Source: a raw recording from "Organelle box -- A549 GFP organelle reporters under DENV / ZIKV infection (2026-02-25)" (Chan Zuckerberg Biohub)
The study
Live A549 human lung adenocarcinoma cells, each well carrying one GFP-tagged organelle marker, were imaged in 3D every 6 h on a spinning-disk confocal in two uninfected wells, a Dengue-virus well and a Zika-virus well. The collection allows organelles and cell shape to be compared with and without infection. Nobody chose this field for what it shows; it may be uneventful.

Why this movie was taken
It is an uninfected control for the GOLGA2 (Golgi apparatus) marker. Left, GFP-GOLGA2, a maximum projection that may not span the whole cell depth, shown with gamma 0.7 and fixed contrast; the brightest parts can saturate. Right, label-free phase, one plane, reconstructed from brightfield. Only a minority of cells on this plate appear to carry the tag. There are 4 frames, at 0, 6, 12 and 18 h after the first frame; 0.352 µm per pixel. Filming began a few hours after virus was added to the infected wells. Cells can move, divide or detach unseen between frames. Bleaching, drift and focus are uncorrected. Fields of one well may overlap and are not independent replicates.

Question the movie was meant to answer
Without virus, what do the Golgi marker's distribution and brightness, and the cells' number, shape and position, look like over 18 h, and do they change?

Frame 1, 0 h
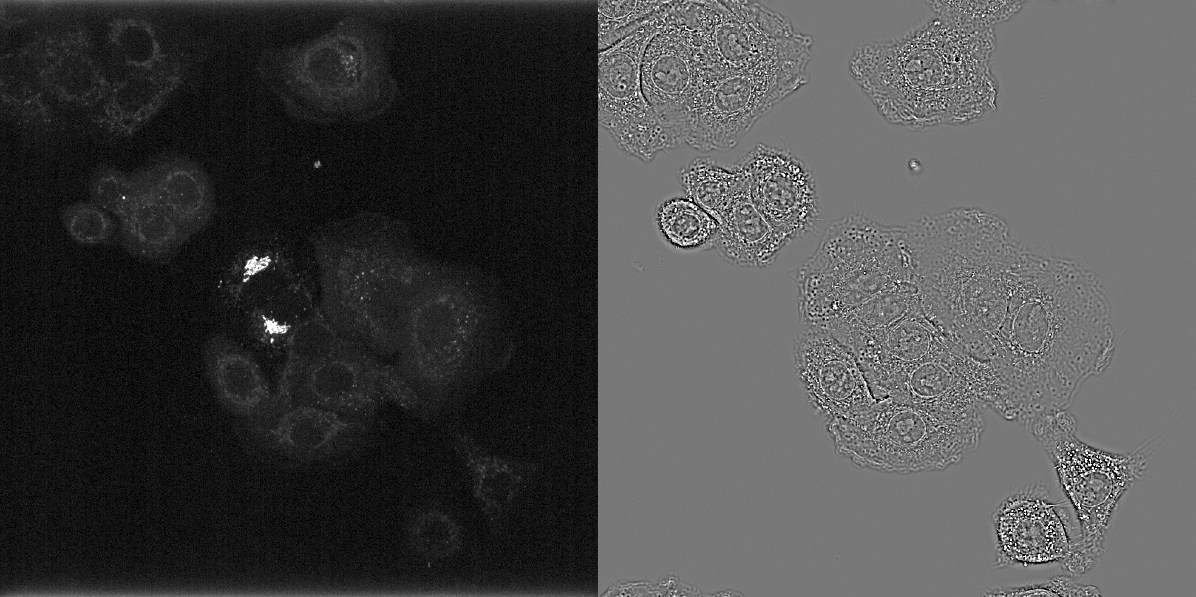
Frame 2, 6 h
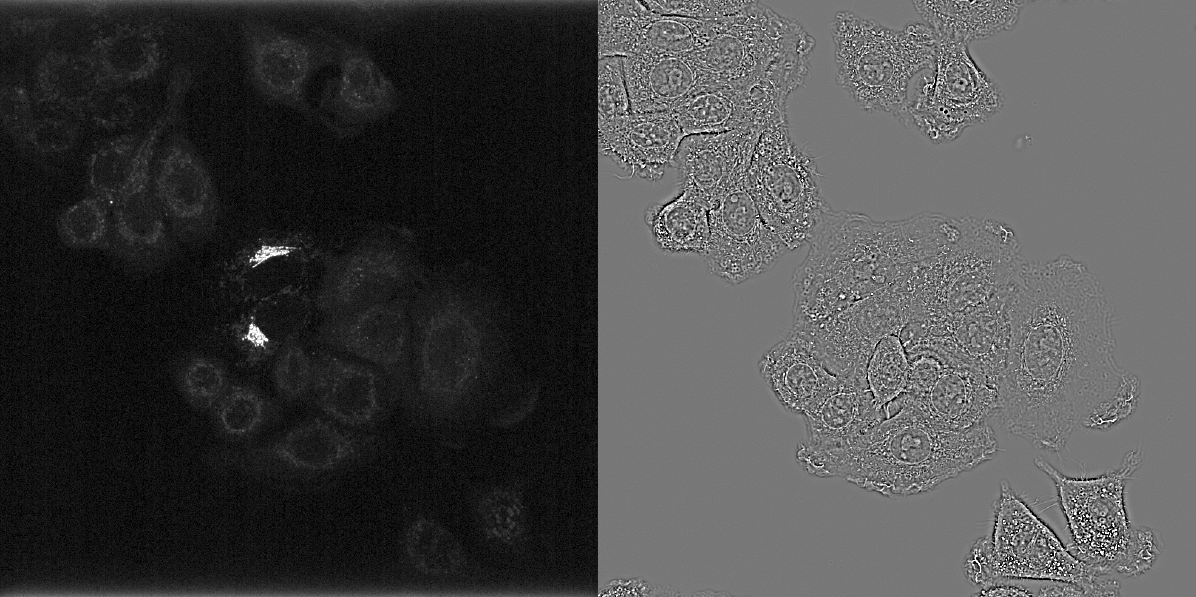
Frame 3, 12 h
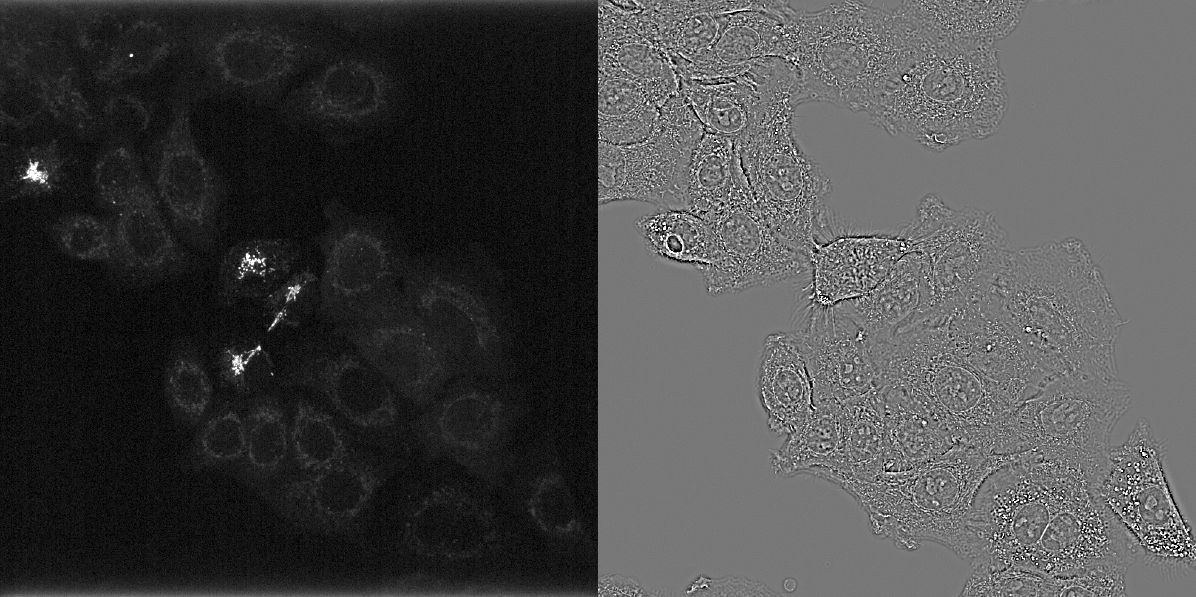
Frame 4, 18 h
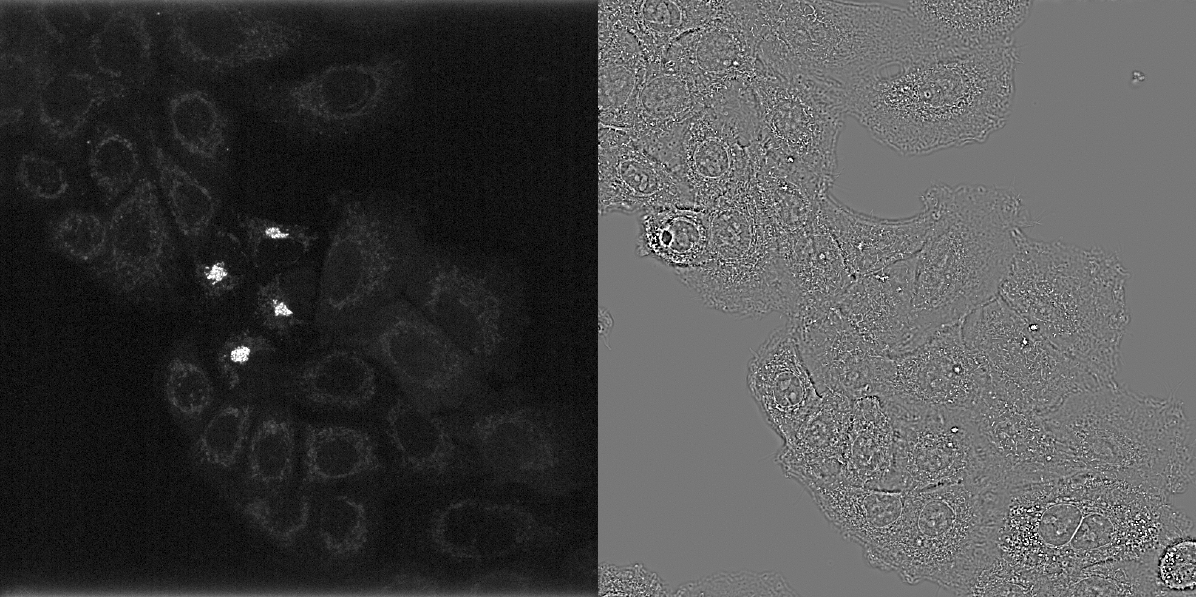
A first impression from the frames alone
Two neighbouring Golgi extend toward one midbody-like body, then each becomes a single compact cluster. Frames: at 12 h two tagged cells occupy the place of one. One Golgi has a smaller second piece and the other a thin arm, and the tips end about 7 µm apart around a small refractile body. At 18 h every Golgi in the group is compact. Established: new daughters can form twin ribbons, one by the centrosome and one by the midbody, which later fuse. Inference: this is that stage in an unperturbed live culture, and it is resolved within 6 h. Only one daughter shows a clearly separate second piece, so the twin state may be uneven between sisters.

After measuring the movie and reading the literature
Sister cells' Golgi reach toward their division bridge
In an uninfected culture, two cells that are probably newly divided sisters each had part of their Golgi pointing at a speck between them that looks like the remnant of division, and six hours later each Golgi was one compact clump, which fits a known step in rebuilding the Golgi after division.

After a cell divides, each daughter rebuilds one Golgi from scattered pieces. The first reader proposed that this field catches that stage. What is missing comes first: division was not filmed, and nothing marks microtubules, midbodies or centrosomes, so the mechanism is untested here.

The description itself is confirmed in one pair. At 12 h two tagged cells sit where one compact Golgi was at 6 h. The upper has a main Golgi and a nearly separate 9.2 µm rod; the lower has a Golgi with a 7.2 µm arm. Their tips are 6.2 µm apart and a refractile body lies between, 3.4 and 3.1 µm from them. At 18 h both Golgi are compact. No GFP crosses the gap. A tip pair placed at random in the sheet has so contrasty a spot near both tips in under 0.3% of placements, though this case was chosen for its look. Projection could make the upper rod look detached or the axes line up, but not create two arms.

A second pair, in another field of the same well, shows a visible thin bridge with a nodule. One Golgi's arm ends 3.0 µm from it; the other Golgi is compact, 23 µm away. In a third pair, only one cell has a sister-facing piece. Over four uninfected movies, by eye and unblinded, 3 of 6 probable new pairs show an extension, 2 of 6 reach a visible body, 1 of 6 show it in both sisters, and 3 of 3 are compact at the next frame. All three are in well B5; none was found in well A5.

Some results go against a strong reading. Stretched Golgi are common: 20 of 74 Golgi-frames reach at least 8 µm, 11 of them without a near neighbour. Pointing at a near neighbour is no commoner than chance, 7 of 47. Long-and-pointing Golgi are 2 of 47 near neighbours, both in these pairs, and 2 of 27 isolated ones. The measure misses the upper rod, so it is weak. A two-piece Golgi in another field may persist at least 6 h after division.

Ordinary post-mitotic reassembly remains the best explanation, about 80%. A single ribbon stretched toward the bridge is a live alternative mechanism for the attached arms; centriole movement there is occasional. The biology is known: PMC5879097 describes two Golgi elements per daughter, one by the midbody, which merge. The record has no paper. What remains is an A549 example and a weak hint that sisters differ. Imaging every 5-10 min with tubulin and centrosome markers would settle it.

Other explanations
1) Unrelated or older neighbours whose Golgi point at each other by chance, or one migrated in: about 10%. For: 6 h gaps, motile cells, stretched Golgi common. Against: shared axis, body between the tips, one-to-two in place. 2) Sisters, body is debris or a granule: about 8%; comparable specks exist. 3) Display or projection artefact: about 2% for the arms themselves. Projection could make the upper rod look separate or the two axes line up; gamma and saturation affect apparent pieces and signal fractions. Sub-mechanism within the best explanation: a single ribbon stretched, for example with a centriole moving to the bridge, rather than a second element: about 25-35%; that movement is occasional and cell-line dependent. The attached arms fit this as well as twins do.

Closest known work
Nearest: PMC5879097 (opened), a review of Arf1/GBF1. Text and Figure 2 caption: two Golgi elements reform in each daughter, one near the midbody or cytokinesis ring, one near the centrosome; the smaller moves along microtubules to the larger and merges (citing Altan-Bonnet 2004; Valente and Colanzi 2015, not opened). Same geometry and outcome; differs in being a schematic, timing the merge to late anaphase in its text, and giving no A549 case or sister difference in the passages read. Left as new: only an A549 example and a weak hint of unevenness between sisters. PMC2893098 (opened): centrioles move to the bridge occasionally and differently between daughters; not Golgi. PMC8834581 (opened): no match for twin or midbody. PMC11747491 (opened): Golgi reassembly in telophase, no twins in the matches. The "Golgi twins" paper (Gaietta) is remembered, not found: a lead only.

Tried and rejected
GFP bridge between the tips: none. Phase contrast as proof of a midbody: rejected. Integrated signal as proof of lineage: only suggestive, saturated. Automatic count of Golgi pointing at neighbours: no population tendency, and it misses the upper rod (a first version failed). Two-piece Golgi in uninfected1_4 at 18 h, (489,411) and (511,428): beside two adjacent nuclei, no visible bridge, not counted; if it belongs to a daughter born before 12 h, two pieces can be present at least 6 h after division, which counts against the 6 h resolution as a rule. Infected wells: no usable comparison.

